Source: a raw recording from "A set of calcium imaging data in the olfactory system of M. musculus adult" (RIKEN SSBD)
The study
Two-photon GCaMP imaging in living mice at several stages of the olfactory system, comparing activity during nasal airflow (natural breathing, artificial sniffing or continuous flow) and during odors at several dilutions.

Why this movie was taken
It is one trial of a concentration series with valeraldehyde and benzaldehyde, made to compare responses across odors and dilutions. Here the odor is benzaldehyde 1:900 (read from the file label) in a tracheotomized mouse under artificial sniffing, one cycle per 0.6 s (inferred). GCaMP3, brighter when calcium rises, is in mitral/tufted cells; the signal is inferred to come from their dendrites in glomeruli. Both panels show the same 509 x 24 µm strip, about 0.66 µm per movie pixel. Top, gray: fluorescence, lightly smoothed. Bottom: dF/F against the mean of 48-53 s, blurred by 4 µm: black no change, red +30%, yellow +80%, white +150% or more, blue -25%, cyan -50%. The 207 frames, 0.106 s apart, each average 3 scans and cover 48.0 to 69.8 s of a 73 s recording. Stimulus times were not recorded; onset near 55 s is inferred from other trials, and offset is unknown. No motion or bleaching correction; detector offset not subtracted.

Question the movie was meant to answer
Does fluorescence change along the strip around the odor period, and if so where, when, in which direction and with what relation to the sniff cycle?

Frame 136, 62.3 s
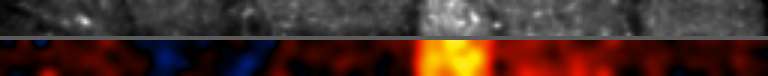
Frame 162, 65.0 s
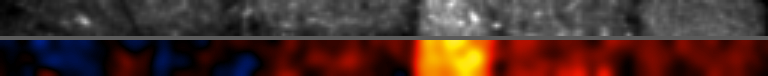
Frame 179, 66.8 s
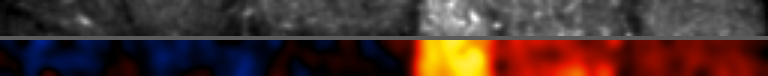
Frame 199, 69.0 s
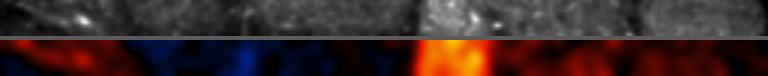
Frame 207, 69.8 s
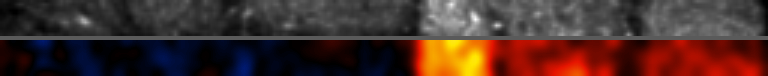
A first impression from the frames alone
Excitation outlasts the probable odor end by more than 8 s without decaying. Seen: after falling at 61.7-62.3 s, the signal settles on a plateau of about 45-85% that beats with the 0.6 s cycle and is slightly higher at 66.8 s than near 63.6 s. Established: GCaMP3 decay takes only a fraction of a second (PMC4429559), so slow indicator kinetics cannot explain it. Inference: odor retained in mucus or tubing may keep being sampled by a sensitive glomerulus, or sensory neurons or local circuits may stay active and be gated by airflow. Odor offset was not recorded.

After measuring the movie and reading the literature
One odor-responsive spot stays active after the smell
In one trial with an almond-like odor, one small relay station in a mouse's smell centre stayed a bit over half as active for about eight seconds after the odor probably ended, pulsing with each artificial sniff while its most strongly driven neighbour was silent; lingering odor is a possible cause but was not tested.

What cannot be tested comes first: there is no odor or valve trace, no same-dose repeat, no image of the sensory axons and no trial with airflow stopped. The cause of the finding is therefore open.

What is seen is solid for one trial. A glomerulus collects the axons of one type of smell-sensing neuron and passes their signal to mitral/tufted cells. In benzaldehyde 1:900, glomerulus G2 falls from about 100% to about 60% and then stays at 56-77% until the movie ends, with a beat of 18-20% at the 0.6 s sniff cycle, against 5.5% before odor. The probable odor end is 61.1-61.6 s: edge, G1 or G1b falls steepest there in 5 of 5 trials. G2 itself falls about 1 s later. The tail lasts at least 8.5 s; the excerpt cuts it off. Motion, averaging and blur cannot produce it, and G1 is silent in the same frames.

How general is it? The plateau in G2 is 1 of 1 at this dose and 0 of 4 in the other trials. At a ninth of the dose G2 has a 3 s tail. Long tails of at least 40% occur in 3 of 25 glomerulus-trial pairs, the other two being G1b with strong valeraldehyde.

Retained odor, resampled by each sniff, is my best guess at about 50%. The tail is longer at the higher benzaldehyde dose, absent in G2 after valeraldehyde 1:2700, and silenced G1 returns sooner at valeraldehyde 1:300 (64.5 s) than at 1:100 (68.7 s). Adsorption of odorants to delivery parts is a recognised nuisance.

Several measurements go against it. The G2 tail at 1:8100 is not significantly sniff locked (R2 0.44, limit 0.55). There G1 stops promptly while G2 continues. Silenced G1 does not return in benzaldehyde 1:900, and G2 does not return in valeraldehyde 1:100. The main plateau and a weak valeraldehyde 1:2700 tail hardly decay. Locking in itself cannot separate residual odor from activity that airflow merely gates. Receptor-specific persistence (22%) and a circuit afterimage (18%) remain live.

The nearest paper opened, PMC13066794, shows long odor-specific post-odor activity in mouse mitral/tufted glomeruli, but inverted relative to the odor pattern. What is left as new is a single example of continued, sniff-locked excitation. The first reader's observation stands; the list of causes offered stays undecided, and its indicator argument is better made from fast falls within these movies than from the cited constant. The source paper was not readable, so it may already plot this. Interest is modest.

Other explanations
(a) Receptor-specific persistence in the nose: long-lived sensory neuron activity, or an odor product that suits G2 (about 22%). For: G2 alone persists when G1 stops; G2 climbs 76 to 101% late in the Bz 1:8100 pulse, and G3 rises to about 33% after odor end. Against: no direct test; G3/G4 also show humps with valeraldehyde.
(b) Persistent bulb circuit activity gated by airflow, an odor afterimage (about 18%). For: long post-odor mitral/tufted activity is published (PMC13066794); poor sniff locking of the Bz 1:8100 tail. Against: there the after-pattern is inverted; G2 has no tail after Val 1:2700 (response weaker there at odor end, 44%).
(c) Longer or leaking odor delivery in this trial (about 7%). For: no valve trace; G2 steps at 62.3 s, later than other regions. Against: edge and G1b fall at 61.1-61.3 s, as in the other trials.
(d) Slow indicator (about 2%). G1 falls by about 50% of F0 within 0.6 s in two sister trials. PMC4429559 does warn that GCaMP3 returns slowly in the bulb, so its 150 ms constant is not by itself the proof the first reader took it for.
(e) Motion, focus, gain, display (about 1%): see controls.

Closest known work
Nearest opened: PMC13066794. Same: odor-specific mitral/tufted glomerular activity in mice long after odor end, with odor timing checked by PID. Differs: their post-odor pattern is anticorrelated with the odor pattern; here one glomerulus excited during odor stays excited, with a sniff beat. What is left as new is only this single odor-dose-glomerulus example; its cause is open.
Patterson, Lagier and Carleton 2013 PNAS (odor afterimage): seen as ref 23 of the above; not read (a check was a guessed id and failed).
PMC4429559 (opened): GCaMP3 in bulb; indicator control.
PMC9352350 (opened): washes delivery parts to minimise odorant adsorption and contamination; supports residual odor as a recognised nuisance, does not measure such a tail.
PMC3578271 (opened): OFF responses of juxtaglomerular cells, different in kind.
PMC7198493 (opened): silencing of OMP-lacking sensory neurons by sustained depolarization; a lead only for G1.
PMC4585128, PMC5951802 (opened): habituation in prolonged odor.
PMC10039900 (opened): enzymes metabolising aldehydes including benzaldehyde; cites Nagashima and Touhara 2010, not read.
PMC11908152 (opened): mitral/tufted concentration series including benzaldehyde; no such tail in the passages read.

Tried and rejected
Rejected as causes: lateral motion, bleaching, gain, repeated frames, slow indicator, the ordinary pre-odor airflow beat (5.5% without raised mean, against 18-20% on about 65%).
Rejected from my own first version: (i) 'sniff locked in every long tail': 4 of 5, and not in G2 at Bz 1:8100; (ii) 'G2, G1b and edge step down together': G2 steps about 1 s later (62.3 s); (iii) a 3-3.5 s odor decay constant. Sniff-phase shifts were computed but are unreliable near the ceiling signal, so no conclusion.
PROCESSING: the movie averages 3 scans per frame, blurs dF/F by 4 um and cuts at 69.8 s of 73 s. Averaging and blur cannot create an 8 s plateau confined to a glomerulus about 35-40 um wide, and the less smoothed gray panel shows it too. The excerpt does hide the plateau's end, so its length is a lower bound, and the missing detector offset affects percent values.

